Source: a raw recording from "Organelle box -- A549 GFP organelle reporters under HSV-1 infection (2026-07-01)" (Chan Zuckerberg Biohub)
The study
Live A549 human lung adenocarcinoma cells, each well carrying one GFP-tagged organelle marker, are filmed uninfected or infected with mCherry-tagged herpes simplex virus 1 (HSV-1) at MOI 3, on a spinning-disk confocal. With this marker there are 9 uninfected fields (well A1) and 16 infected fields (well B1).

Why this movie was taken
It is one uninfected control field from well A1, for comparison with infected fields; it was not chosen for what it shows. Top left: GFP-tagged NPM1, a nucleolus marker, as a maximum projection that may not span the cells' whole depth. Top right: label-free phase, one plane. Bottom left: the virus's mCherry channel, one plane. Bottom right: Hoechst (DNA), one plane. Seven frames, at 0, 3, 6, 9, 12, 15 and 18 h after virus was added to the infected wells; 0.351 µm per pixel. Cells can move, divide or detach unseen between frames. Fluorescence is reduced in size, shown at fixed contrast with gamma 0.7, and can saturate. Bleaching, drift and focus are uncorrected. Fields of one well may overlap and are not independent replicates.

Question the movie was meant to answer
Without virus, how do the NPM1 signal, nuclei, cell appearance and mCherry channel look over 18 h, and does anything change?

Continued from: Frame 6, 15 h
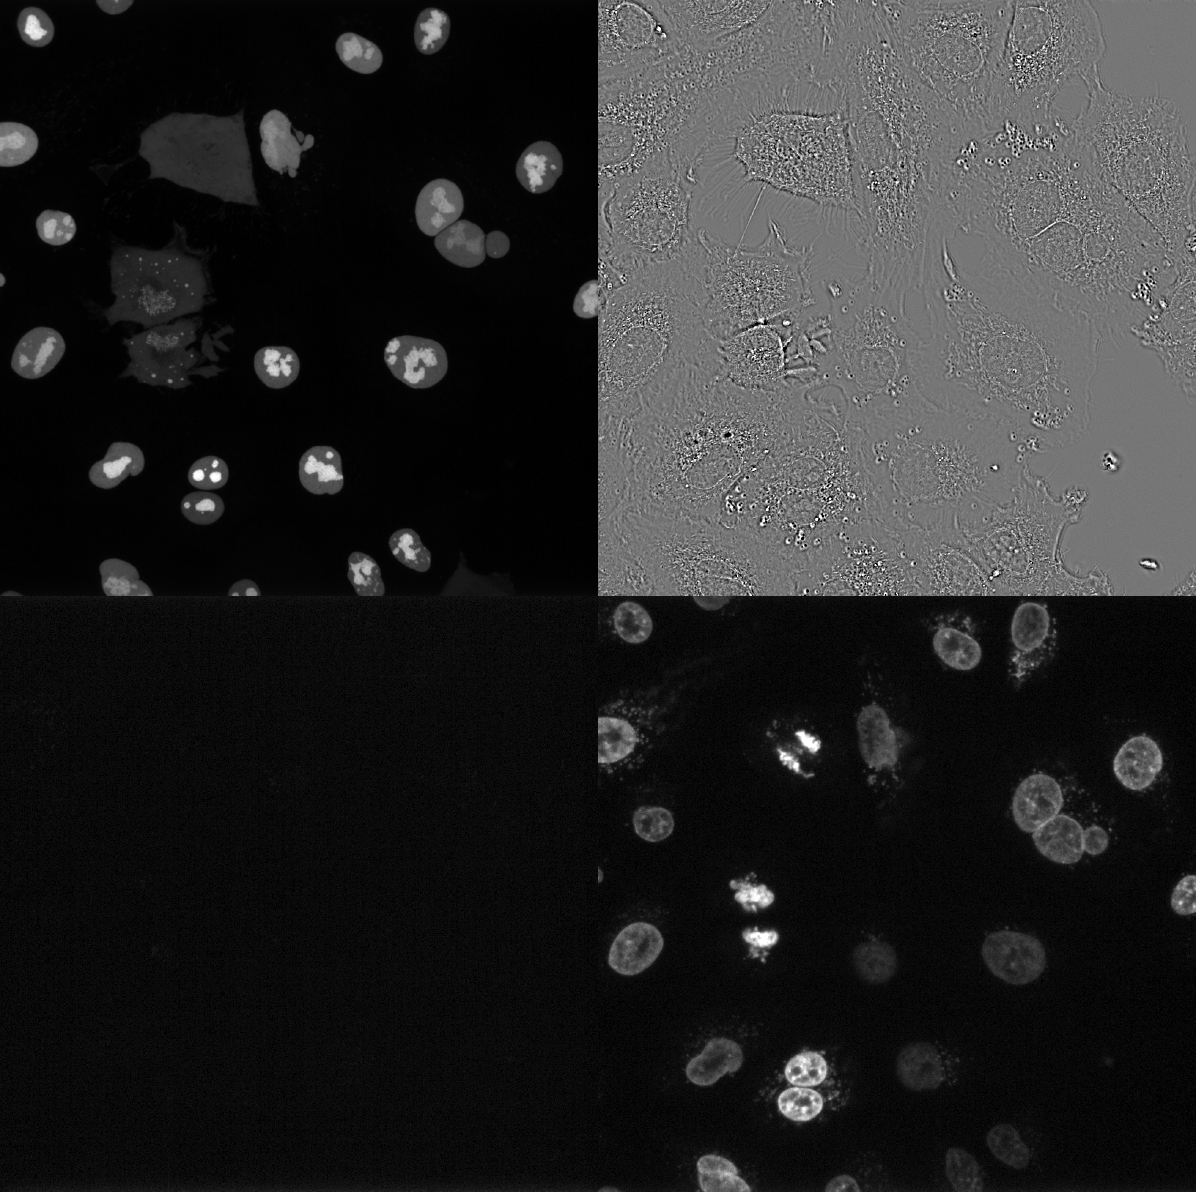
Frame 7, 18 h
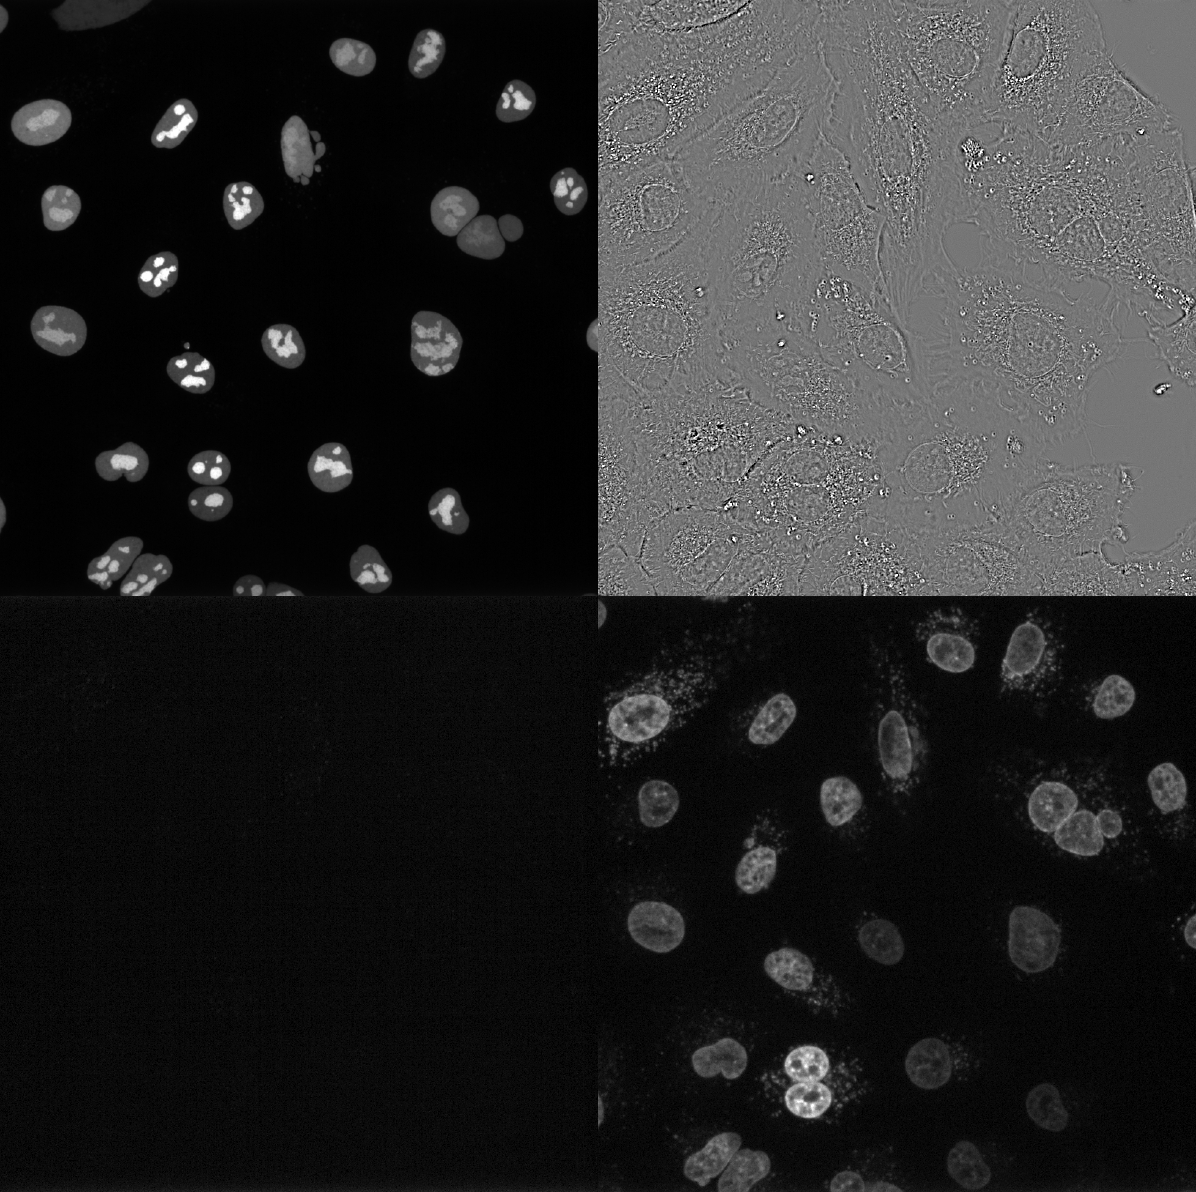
Both divisions have probably finished, and their daughters have rebuilt nucleoli within 3 h. Four nuclei now occupy the area of the two 15 h mitoses, in spread cells whose likely sisters are about 37 µm apart. Each holds a few compact NPM1 bodies, brighter than most neighbours' nucleoli, over dark cytoplasm; the evenly spread NPM1 and droplets are gone. This fits CDK1 shut-off, nuclear re-import and resumed rRNA synthesis drawing NPM1 into fusing prenucleolar bodies. One daughter keeps a tiny NPM1 speck outside its nucleus, perhaps a leftover droplet or micronucleus.

Another cell has probably gone through the whole cycle unseen since 15 h. Near the upper side of the sheet, one nucleus of about 200 µm² has given way to two of about 130-140 µm² with matching Hoechst and several separate nucleoli, 36 µm apart. At the lower edge two touching nuclei lie where one folded or overlapping bright nucleus lay; division or nuclei shifting into view would both fit. A cell at the upper edge has NPM1 throughout its visible part, suggesting mitosis or envelope rupture, but its chromatin is not in view. The large nucleus's nucleoli are dimmer and more dispersed, without condensed chromosomes. The fragmented nucleus keeps its side lobes and nearly even NPM1.

The Hoechst-intense pair keeps its nucleoli and mCherry remains dark, so division and a few abnormal nuclei, not virus, account for the NPM1 changes here.

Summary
NPM1 concentrates in the granular component of nucleoli, where ribosomal subunits are assembled, and exchanges with a nucleoplasmic pool. In this uninfected field most interphase cells kept bright, lobed nucleoli for 18 h while migrating. The clearest changes came from division. At 9 h a cell probably in late anaphase or telophase had NPM1 throughout, a granular NPM1 patch on its chromatin and cytoplasmic droplets. Two small nuclei with several NPM1 bodies had probably replaced one by 12 h, and again near the lower edge by 15 h. At 15 h one cell was in probable anaphase with NPM1 evenly spread, and a daughter pair had the same patches and droplets as the 9 h cell. By 18 h four nuclei with compact, bright nucleoli occupied that area, and elsewhere two small nuclei had probably replaced one, so disassembly and rebuilding can fit within a single 3 h interval. CDK1 control of this cycle is known from other work (PMC4449194). A few abnormal nuclei behaved differently: one fragmented nucleus lost its cytoplasmic NPM1 haze by 3 h and much of its nucleolar contrast by 6 h, without visible mitotic chromatin.

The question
The movie answers this clearly for this field and only partly for uninfected cells in general. Without virus, mCherry stays at background in every frame, most nucleoli persist, and the cells stay attached and move. Visible nuclei rise from about 22 to 29, counting those at the edges, through division and possibly migration. NPM1 nevertheless changes: it spreads through mitotic cells (9 and 15 h), returns to daughter nucleoli (12, 15 and 18 h), and becomes nearly even in two abnormal or elongated interphase nuclei (3–9 h). Diffuse NPM1 alone therefore does not indicate infection. Three-hour gaps, edge cells and one field limit how common each event is, and no infected field is shown here.

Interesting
1. Nuclear abnormality may go with weak nucleolar NPM1. The fragmented nucleus and the touching pair with a satellite nucleus both show low contrast for most of the movie. In the pair, one nucleus and its satellite lost about half of their nucleoplasmic NPM1 over 18 h, with the sharpest fall by 9 h, while the partner lost about 30%. Lower rRNA synthesis, faulty import or excess NPM1-GFP could explain it. Confidence is low, with so few cells. EU labelling, with fibrillarin, lamin and total NPM1 staining, would test it.

2. The two small, Hoechst-intense nuclei stay paired for 18 h, apparently inside one cell, with intact nucleoli and no division, although their Hoechst signal falls by about half. This suggests a viable binucleate cell, perhaps from failed cytokinesis. Confidence is moderate. A membrane marker, DNA-content measurement and earlier filming would test it.

3. Hoechst brightness differs between cells, and the probable daughters of weakly stained nuclei are also weak (12–18 h), while those of brighter nuclei stay brighter. Dye efflux could be inherited; a minority of A549 cells is known to be Hoechst-low in a verapamil-sensitive way and rich in ABCG2 (PMC6000669). Confidence is low, because focus, DNA content and uncertain lineage could also explain it. An ABCG2 inhibitor, full z-stacks and frequent imaging would separate these.

